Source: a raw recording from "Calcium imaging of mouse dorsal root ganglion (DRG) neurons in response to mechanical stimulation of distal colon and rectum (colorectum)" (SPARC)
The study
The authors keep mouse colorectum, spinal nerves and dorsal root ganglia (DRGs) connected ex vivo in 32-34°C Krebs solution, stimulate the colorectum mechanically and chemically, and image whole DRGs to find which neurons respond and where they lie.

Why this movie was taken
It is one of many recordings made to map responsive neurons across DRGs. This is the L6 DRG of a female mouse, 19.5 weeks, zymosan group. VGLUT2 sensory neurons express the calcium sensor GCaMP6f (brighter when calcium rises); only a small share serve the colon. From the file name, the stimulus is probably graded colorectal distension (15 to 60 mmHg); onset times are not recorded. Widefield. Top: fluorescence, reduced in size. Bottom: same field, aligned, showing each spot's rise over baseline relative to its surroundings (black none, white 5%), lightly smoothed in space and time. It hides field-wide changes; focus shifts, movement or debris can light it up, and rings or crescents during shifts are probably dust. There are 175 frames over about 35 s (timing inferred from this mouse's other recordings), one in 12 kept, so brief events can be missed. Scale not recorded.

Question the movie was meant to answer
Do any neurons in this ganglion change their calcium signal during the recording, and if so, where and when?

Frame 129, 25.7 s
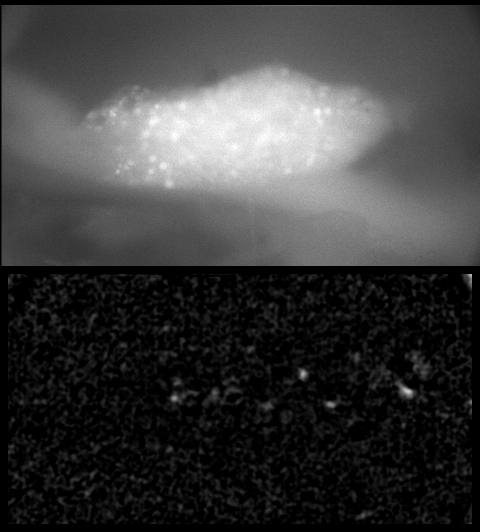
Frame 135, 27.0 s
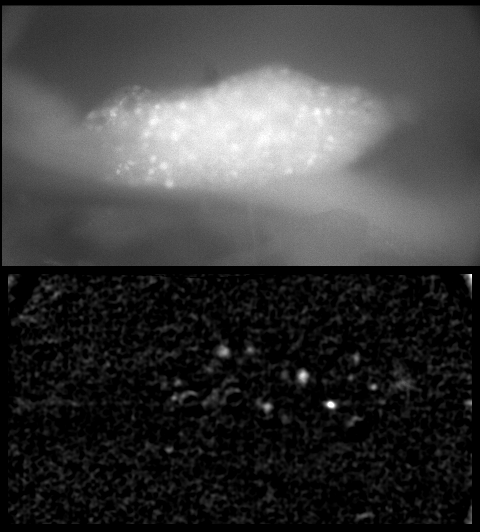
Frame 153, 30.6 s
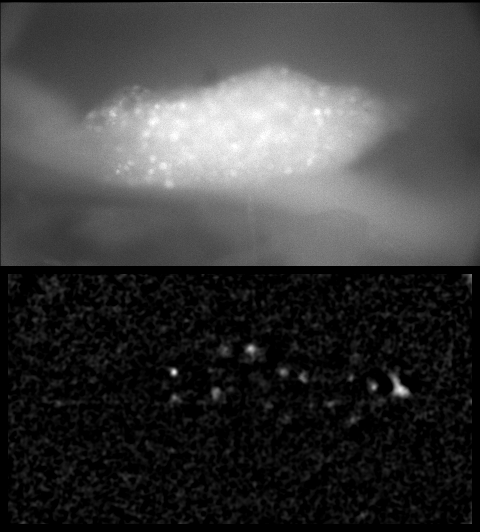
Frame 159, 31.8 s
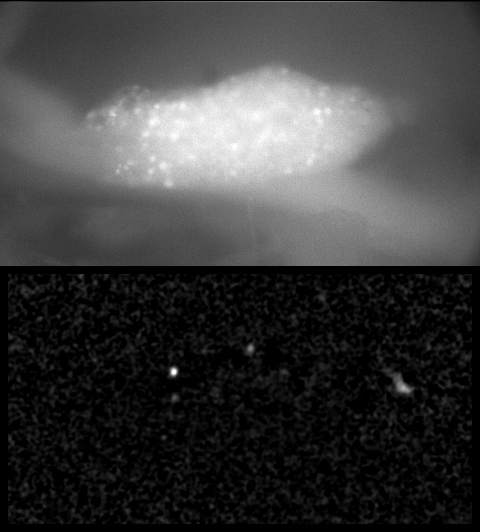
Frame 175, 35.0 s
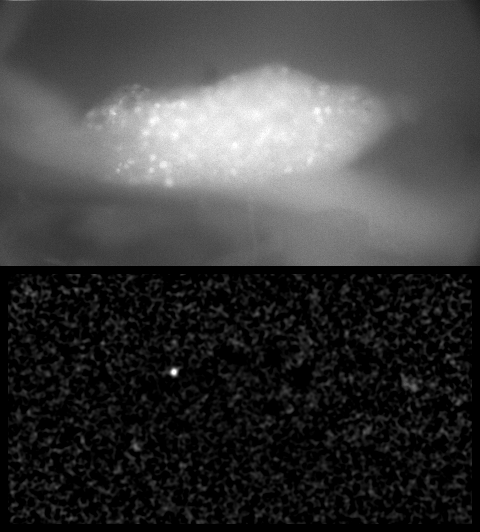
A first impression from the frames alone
One neuron switches on late in the fourth round, keeps rising through the release and stays on to the end. Seen: this soma shows no clear signal in the earlier rounds, begins to rise after about 28.2 s, is bright by 30.6 s, and holds an almost unchanged level to 35.0 s while nearly every other responder recovers. Known: GCaMP6f should fade within about one to three seconds without new calcium entry, so a plateau of more than 4 s implies continuing spikes or sustained calcium. Guess: it is afterdischarge in a high-threshold or previously silent afferent, possibly sensitised by zymosan, triggered by the strongest step. Unrelated spontaneous firing, or calcium overload in a damaged cell, would look the same in a single trial. Residual displacement is less likely because the rise straddles the ganglion's return and neighbouring bright somata do not change with it.

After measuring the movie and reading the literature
Late, non-fading neuron may switch slowly by itself
One small nerve cell brightens about two seconds into the fourth displacement of the ganglion and stays bright to the end, but the same cell also looks raised from the start in two of three other recordings of this ganglion, so it may have a slow on/off state of its own rather than an after-effect of the strongest stretch; cause and order of recordings are untested.

What cannot be tested here comes first: there are no time stamps, no nerve block, no repeat at the same focus and no full-rate file. The cause is therefore open, and everything below concerns one cell.

The signal is real. A small soma near the upper edge of the speckled half is flat through three displacements of the ganglion, starts to brighten about 2 s into the fourth, reaches half its height at 28.9 s and holds +6.6% over its local ring to the end. Random spots give -0.02 +/- 0.29%. It keeps its place in the tissue when the ganglion returns, so it is not dust. It is the only one of 21 active spots in this movie to end near its maximum. Its plateau slope is 0.06 +/- 0.12 %/s, while four other responders decline over seconds. Part of the apparent further rise at release is recovery from a local offset. Image reduction cannot make such a plateau, but 5 Hz sampling can hide spikes.

The first reader guessed afterdischarge after the strongest step. Other recordings of the same ganglion weaken this without excluding it. The cell is low and flat in the layer 2 shear recording, and looks raised from the first frame in both layer 1 recordings. With blur and gain matched, its excess there (0.052, 0.047) is the largest in the whole ganglion and matches the late spot in place and size. In Lyr1_3s it then fades by 2.1%, more than any of 83 controls and independently of sharpness. It follows neither distension nor shear there.

Two results speak against this reading. A second spot has nearly the same layer 1 excess without a clear fade, so depth of focus could produce it. The smaller fade in Lyr1_2d tracks sharpness and is dropped. A cell already high might also be unable to respond further.

I therefore hold a slow high-calcium state, not specific to the top step, at about 50%, and afterdischarge at 25%. Tissue position suggests layer 1 came first, which would mean the cell had been on, recovered and come on again; in the reverse order one long event would do.

Ongoing firing would suffice as mechanism: GCaMP6f gives a raised, unresolved level at 8 Hz (PMC6513768), and PMC11017743 showed with lidocaine that spontaneously active ganglion neurons sit above their true baseline. Neither spikes, colonic origin nor a zymosan effect is shown here. The parts of the source paper that I read report threshold classes and no persistence.

The useful caution is small: a neuron that looks like a late high-threshold responder in one recording should be checked against its level in the others.

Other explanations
1) Afterdischarge of a high-threshold or sensitised afferent, set off by the fourth step: 25%. For: starts about 2 s into the largest displacement, outlasts it by over 4 s. Against: no measurable decline, no response to the same kind of protocol in Lyr1_2d and a raised level there, though a ceiling or focal plane could explain both. One event of one cell.
2) One long event lasting across recordings, layer 2 taken before layer 1: 12%. For: the cell is high at the end here and in both layer 1 movies. Against: numbering and tissue position favour layer 1 first, without proof. A distension trigger would remain possible.
3) Calcium overload of a damaged cell: 8%. For: no decline. Against: constant width, and recovery if layer 1 came first.
4) Motion, focus, dust or a settled particle as the source of the rise in this movie: 3%. Against: fixed tissue position across a 5 px return, no control spot does it.
Caveat to the best reading, about 35%: the layer 1 excess is only depth of focus (second spot). Against: the Lyr1_3s fade. If the caveat holds, only Lyr2_2s remains as comparison and rival 1 rises to about the same weight as spontaneous activity.

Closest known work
Nearest opened: PMC11017743 (opened at passages): in vivo L4 DRG, GCaMP6s, inflammatory pain. Spontaneously active neurons sit above their true baseline, shown with lidocaine on the nerve. Same: ongoing activity holding calcium up. Differs: sensor, nerve, in vivo, and a causal block that is absent here. Left as new: at most one ex vivo L6 soma seen going up during a distension series and looking raised in two of three other recordings.

PMC6513768 (opened in part): same group, L6 afferents, same steps. GCaMP6f resolves spikes to 4 Hz and gives a raised, unresolved level at 8 Hz, which fits a ripple-free plateau. No persistence in the parts read.

PMC7991386 (opened in part): same preparation and sensor; raised baseline with fast firing; no cell that stays on after release in the parts read.

Abstracts only: PMC5117853, where silent skin afferents that gain mechanosensitivity after inflammatory soup were rare; PMC10076432, un-silencing of silent nociceptors; PMC3791392, stretch firing of colonic endings. Feng and Gebhart 2011 on silent colorectal afferents is seen only as a reference.

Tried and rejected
- Dust or optics artefact: rejected by fixed tissue position.
- Rise linked to the release: the step at frames 152-153 is partly recovery from a local offset of about -1.1%.
- Plateau as display clipping: rejected with the unclipped trace.
- Start-to-start comparison between layers without matching: confounded by focus; the cell then ranked only 97th and 95th percentile. Blur and gain were matched, then the population was widened to the whole ganglion.
- Fade in Lyr1_2d as evidence: withdrawn, it tracks sharpness.
- 'Stays on' as a unique feature: withdrawn across movies; 4 of 86 active spots in the four movies end at 80% or more of maximum, though the others rise nearer the end or are weak.
- 20200910: registration failed, not counted. The first script failed on a missing module.

